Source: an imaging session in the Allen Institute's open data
# The top of visual cortex changes its cast for each kind of stimulus, and the last cast can echo on a blank screen

For four minutes a mouse watched small black and white squares flicker on a screen. Then the screen went grey, and the uppermost cells of its visual cortex fell almost silent. Twenty-five seconds later, thirty of the cells that had answered the squares fired together, with nothing to look at. Such bursts returned for more than three minutes. Later the mouse watched a film, and the pause that followed brought bursts again. This time they came from the cells that had answered the film, and the square cells stayed quiet.

These echoes stand out because each kind of stimulus strongly drives a different small set of cells. The session also holds two natural experiments. The mouse narrowed its eye to a slit and its cortex went on seeing. And after the protocol ended, a few previously quiet cells began to track where the eye was pointing.

## The circuit and the experiment

Primary visual cortex receives the eye's signals through the thalamus, mainly in layer 4. Layer 4 drives the excitatory pyramidal cells of layers 2 and 3, which excite one another, recruit local inhibition and pass their output to other cortical areas. The cells recorded here form the top of that sheet, 50 to 130 µm below the surface. They lie directly under layer 1, which carries feedback from higher areas and signals about the animal's state.

The animal was a four-month-old female whose excitatory neurons made the calcium indicator GCaMP6s. Six planes, 16 µm apart, were each imaged six times a second for an hour in the Allen Institute's V1 Deep Dive project. Counting cells seen in several planes only once leaves 1,034 neurons, just 77 of them in the top two planes. "Activity" below means firing estimated from calcium, after removing the glow of the surrounding axons and dendrites.

The mouse had no task. It was head-fixed, free to run, and ran 40% of the time. It saw five kinds of stimulus: drifting gratings filling the screen, the same gratings in a 30° patch, sparse flashing squares, photographs at about three a second, and a 30-second film shown ten times. All measurements come from this one session in one mouse. Other people's results are named as such.

## 1. Each kind of stimulus recruits its own cells

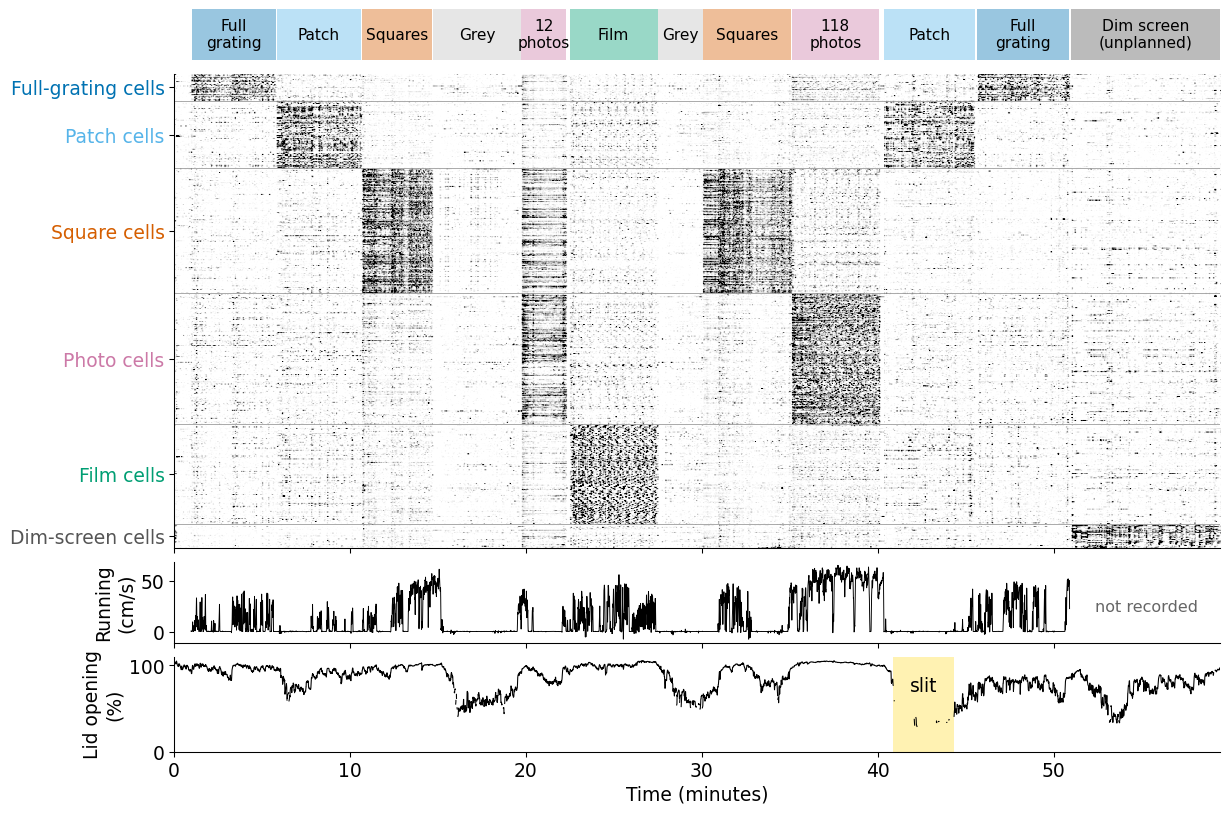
*The whole hour. Each row is a cell with a clear favourite stimulus, dark when active. The dim screen is inferred from the pupil (section 7). Running and eyelid opening are below.*

The stimuli raised mean activity to between 2.6 times its grey-screen level (full gratings) and 6.8 times (photographs, seen mostly while running). Gratings drew tuned responses from 58% (full) and 41% (patch) of cells. The squares revealed a receptive field, the spot of the screen a cell watches, in 47%. The film drove 65% reliably and the photographs 73%. In all, 98% of cells responded to at least one kind of stimulus, but only 6% to all five. Imaging easily misses silent cells, so these fractions are probably overestimates.

Strong responses were much rarer. For each kind of stimulus, one tenth of the cells supplied about half of all activity, and it was largely a different tenth each time. Cells' activity levels correlated at 0.78 to 0.92 between repeats of the same material, even 45 minutes apart. Between different kinds the correlation averaged 0.07. Even photographs and film, both natural scenes, gave only 0.05. The pattern held when only running periods were compared, so neither drift nor running explains it.

Content mattered too. The first and last 15 seconds of the film correlated at only 0.44. A loop of twelve photographs gave 0.61 with the full set of 118, and 0.27 with the squares.

In 634 cells, one kind of stimulus accounted for over half of the activity summed across the five. I call these photo cells (184), square cells (176), film cells (144), patch cells (93) and full-grating cells (37). They were thoroughly intermingled: next-door neighbours shared a favourite no more often than distant cells, 22% against 23%.

The names are a convenience and do not establish cell types. Dealing out each stimulus's responses to cells at random yields just as many specialists. The casts are nearly independent draws from one population. The likely cause is that each cell needs a particular conjunction of size, shape and timing to overcome strong inhibition, and each kind of stimulus supplies different conjunctions.

## 2. The most recent cast bursts on a blank screen

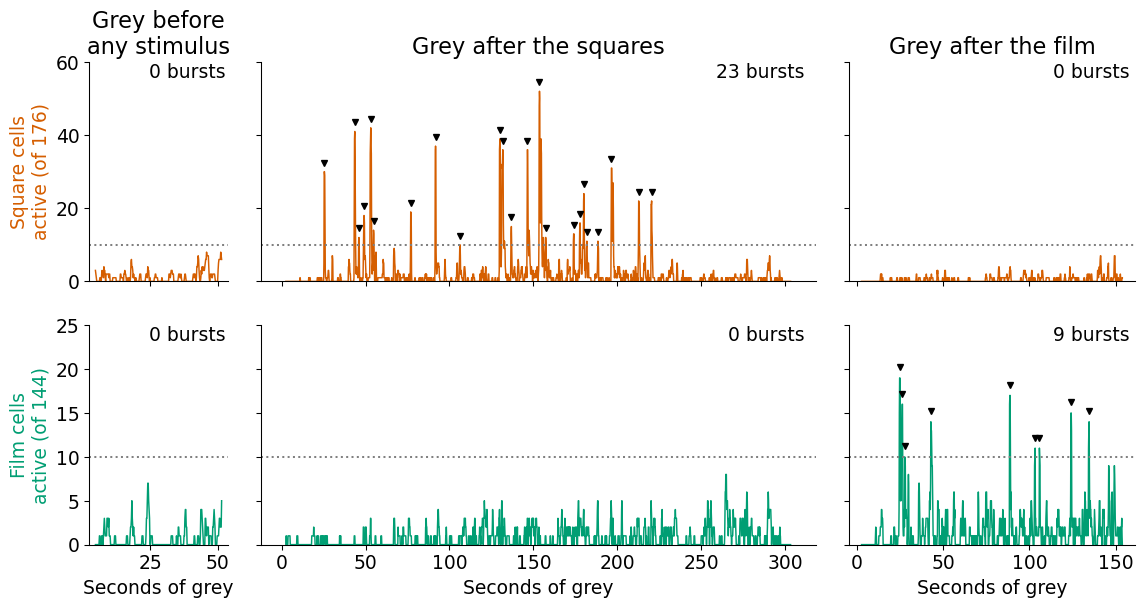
*Square cells (top) and film cells (bottom) during three pauses. The first and last were unlogged and are presumed grey. Triangles mark bursts, in which at least ten cells of the group were active within half a second.*

In the five minutes of grey after the squares, square cells produced 23 bursts and film cells none. In the two and a half minutes after the film, film cells produced nine and square cells none. Photo cells burst once or twice in each. Had the cells fired equally often but independently, bursts would have been very rare: 500 shuffles never gave more than two.

A burst lasted about 0.4 seconds, close to the limit of what this imaging resolves. It typically involved 22 square cells (up to 52) or 14 film cells (up to 19), scattered across the field and through several planes. In both periods the first came 25 seconds after the stimulus ended. Square bursts stopped after 220 seconds, leaving the last 80 seconds of grey without any.

The bursts were selective. During a square burst, the share of square cells that were active rose from 1.3% to 14%, while that of all other cells barely moved, from 1.1% to 1.4%. Cells that preferred dark squares took part most: 32 of 95 joined at least a quarter of the bursts, against 4 of 45 that preferred bright squares. Film bursts resembled particular moments of the film, with a median best match of 0.68, against 0.43 when each cell's film response was shifted in time. Six of the nine matched the same moment, about 20 seconds into the clip.

Movement is an unlikely source. The mouse was not running for 31 of the 32 bursts, and none fell within a second of a detected rapid eye movement. The eyelids typically moved no more than usual before them. Pupil size was similar in the two long pauses. Square cells identified only from a later showing of the squares burst in the same way.

Other work has found that groups of layer 2/3 cells fire together both spontaneously and in response to stimuli (Pérez-Ortega and colleagues, 2021). In anaesthetised rats, spontaneous waves resemble a recently repeated stimulus for some minutes (Han, Caporale and Dan, 2008). My guess is that minutes of joint firing briefly strengthen the connections within a cast, or raise its excitability, so that a chance input can ignite it. The initial silence would be the time needed for adaptation to wear off.

Each pairing of stimulus and long pause occurred only once, and I noticed the effect without having predicted it. Neither group burst in the 47 seconds before the first stimulus, but the mouse then seemed more alert, with a pupil half as wide again. With a looser criterion of eight cells, square cells burst twice in that time, so the group may have existed beforehand. The bursts could also be inherited from the retina or thalamus.

## 3. A larger grating silences some cells and recruits others

Filling the screen with a grating gave less activity than showing the small patch: 43% as much at rest and 54% as much during running. The typical patch-tuned cell kept only 11% of its response when its favourite grating was enlarged, and 71% of these cells lost more than half.

This is surround suppression. Other work attributes much of it to somatostatin interneurons, which pool activity over a wide area and inhibit pyramidal cells (Adesnik and colleagues, 2012). It is also known to weaken during running (Ayaz and colleagues, 2013).

Suppression is only part of the change, however. Of cells tuned to the full grating, 59% lost more than half their response when it shrank to the patch. Some may need the surround, and others probably had receptive fields at the edge of the patch, which was about one square off centre. The 290 cells tuned at both sizes kept their preferred orientation, to within a median of 12°. Size mainly decided which cells fired.

## 4. Cells join a response in a repeatable order

Among 299 cells strongly driven by full gratings, the calcium response to the favourite grating reached half its peak after a median of 0.63 seconds. The fastest tenth got there within 0.27 seconds, and the slowest tenth took more than 1.24. The order repeated across separate trials (correlation 0.58) and was unrelated to depth. Calcium accumulates, so these times describe how firing builds and are longer than first-spike delays.

Timing offers one clue to the casts. Cells at least twice as active for photographs as for film took 0.54 seconds, while those with the opposite bias took 0.84. Slow cells may be unable to follow pictures that change three times a second. Against this, the two groups were equally fast for the patch, at 0.55 and 0.54 seconds, so the surround may be what holds film-biased cells back. Part of the delay still seems to belong to the cell or its inputs: among 112 cells strongly driven at both sizes, the two delays correlated at 0.48.

## 5. Running doubles visually driven activity

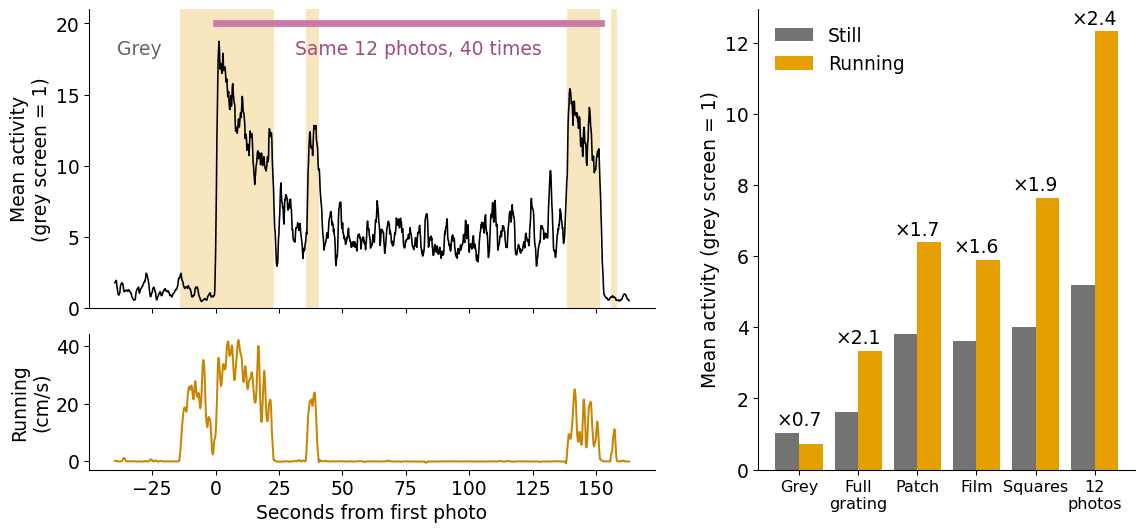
*Left: mean activity around a repeating loop of twelve photographs, with running shaded. Right: activity at rest and during running for each display.*

Running multiplied mean activity by 1.6 to 2.4 under the five displays at right that contained a pattern. It acted much like a switch. With the squares, the factor was 1.8 at 3 to 10 cm/s and still 1.8 above 40 cm/s, although the film showed some growth with speed. The extra activity carried information. The population identified which of twelve directions a full grating moved in on 97 of 98 running trials, against 68 of 85 resting trials.

On grey, activity during running was 0.7 times its resting level. Most of that running came just after a stimulus, when activity was low even at rest (0.6 times, after the film). One 13-second bout began after nearly five minutes of grey, and it left activity unchanged (0.94 times). This departs from Pakan and colleagues (2016), who found that running raised excitatory activity on grey nearly as much as during gratings. With only one such bout here, the difference is tentative.

The loop of twelve photographs shows how running can mimic habituation. Activity averaged 12.9 times the grey level over the first six loops, while the mouse ran. It settled at 5.1 during the long rest that followed. When the mouse ran again for the last four of the forty loops, activity returned to 11.4. Some true adaptation is likely, since activity fell by a third within the first bout. Yet most of the lasting decline was reversed as soon as the animal moved.

Individual cells differed widely. Of 285 cells clearly active during the squares, 171 were significantly boosted and 8 suppressed, and the middle 80% of factors ran from 0.9 to more than 4. A cell's boost was moderately consistent between two showings of the squares (correlation 0.51) and between squares and the looped photographs (0.55). It hardly carried over from squares to film (0.14), so it may depend on which input is driving the cell.

A wider pupil alone did not reproduce the boost. In the resting mouse, activity during squares and full gratings was on average no higher when the pupil was large. The doubling also survived matching for gaze and eyelid opening. Running probably amplifies existing visual drive, through neuromodulators and altered inhibition. Neither influence was recorded here.

## 6. The cortex keeps seeing through a slit

This mouse's eyelids drooped during long rests, closely following its pupil (correlation 0.80). About half a minute after its longest run, the eye narrowed so far that the camera lost the pupil for 92% of the next three and a half minutes. In the few measurable moments, the opening was about 35% of its height during running. This is the yellow band in the first figure.

Fifty-seven patch gratings were shown with the pupil hidden, and they evoked 85% of the usual resting activity. Response patterns from open-eye trials identified the direction of motion in 68% of them. The figure for resting trials with the eye open was 70%, and chance is 8%. Light diffusing through a closed lid is unlikely to convey direction so well, so a gap probably remained.

What changed most was timing. With the eye open, population firing rose to a sharp peak 0.36 seconds after the grating appeared. Through the slit that early peak was missing, and firing climbed to a broad maximum at 0.78 seconds. Open-eye trials from the same block kept the early peak, which argues against slow drift. A dimmer retinal image would slow responses in this way, and so might drowsiness. The recording cannot separate the two, or tell whether the mouse was sleepy or its eye irritated.

## 7. After the protocol, a few cells follow the gaze

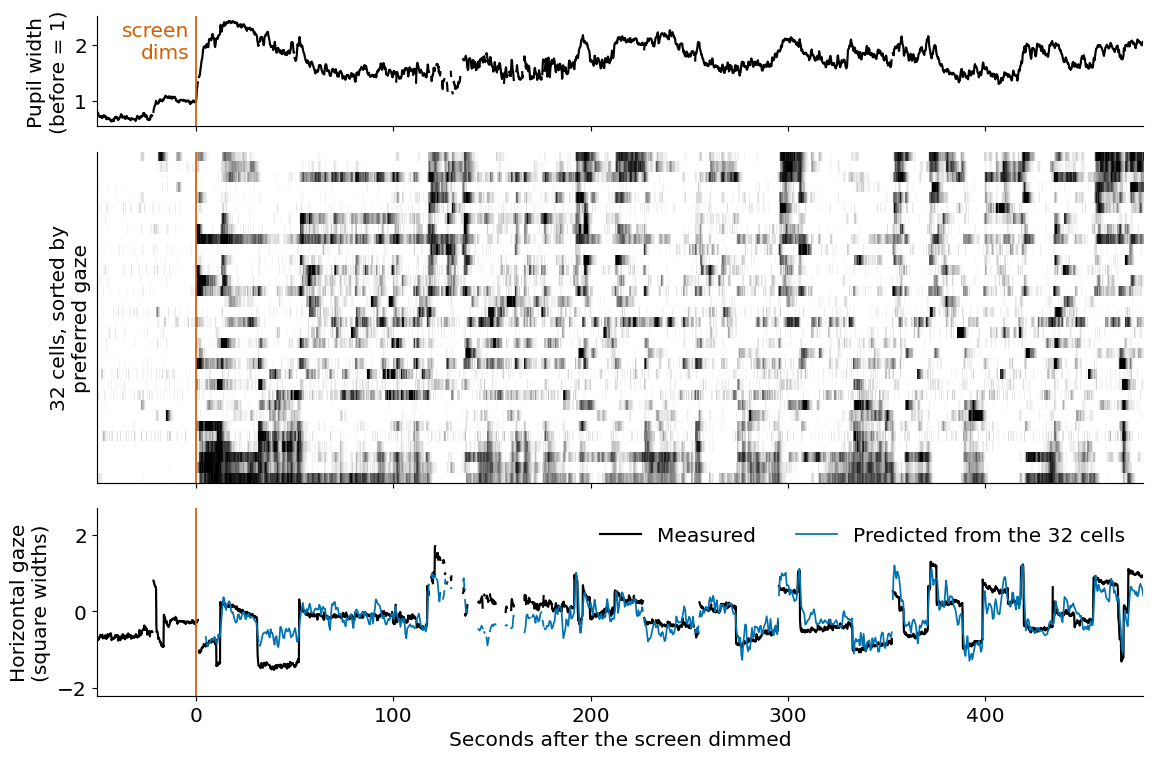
*The minutes after the last grating. Cells switch on and off as the eye moves. The blue prediction for each stretch was learned from the other stretches. The gaze scale is approximate.*

Nine seconds after the last grating, the pupil abruptly widened, and it averaged about 1.7 times its previous width for the next eight minutes. The screen had probably dimmed, although neither it nor running was recorded. Thirty-two cells, 3% of the population, became more than twice as active as they had been for any of the five kinds of stimulus. They supplied 44% of all activity, and in the eighth minute they still fired at three quarters of their first-minute level.

The same cells supplied 39% of activity in the first seven seconds of the recording, when the pupil was also wide. They fell silent as it constricted. Their firing at the end is therefore unlikely to reflect fatigue or damage.

Their activity depended on where the eye pointed. Thirteen fired more with gaze to one side and eight with gaze to the other. Together the 32 predicted 64% of the variance in horizontal eye position, and still 55% more than five seconds after an eye movement. The remaining thousand cells together did nearly as well (57%). On grey the 32 predicted almost none, but the whole population still predicted 40%, perhaps partly because gaze there shifted with alertness. Rapid eye movements also briefly raised population activity by 75% in the dim period, against an unreliable 30% on grey.

Visual cortex is known to receive a non-visual signal about rapid eye movements (Miura and Scanziani, 2022), but a simpler account fits these 32 cells. Receptive fields move with the eye. During the squares, they shifted across the screen by about one square width between the leftmost and rightmost thirds of gaze positions. If the dim screen held a stationary pattern, perhaps a computer desktop, each eye movement would park an edge on a new set of cells. That pattern is my guess. If it is right, some cells at the top of cortex report a motionless image for tens of seconds, fading by about a third in the first few and little thereafter.

## What this suggests about the circuit

In this mouse, the top of layer 2/3 was nearly silent by default and highly selective when driven. The stimulus and the direction of gaze determined which cells fired, and running roughly doubled how much. Recent experience appeared to shape the little activity that remained on a blank screen. The direct test would be to alternate squares, film and grey several times in changing order, and see whether the bursts always follow the most recent cast.

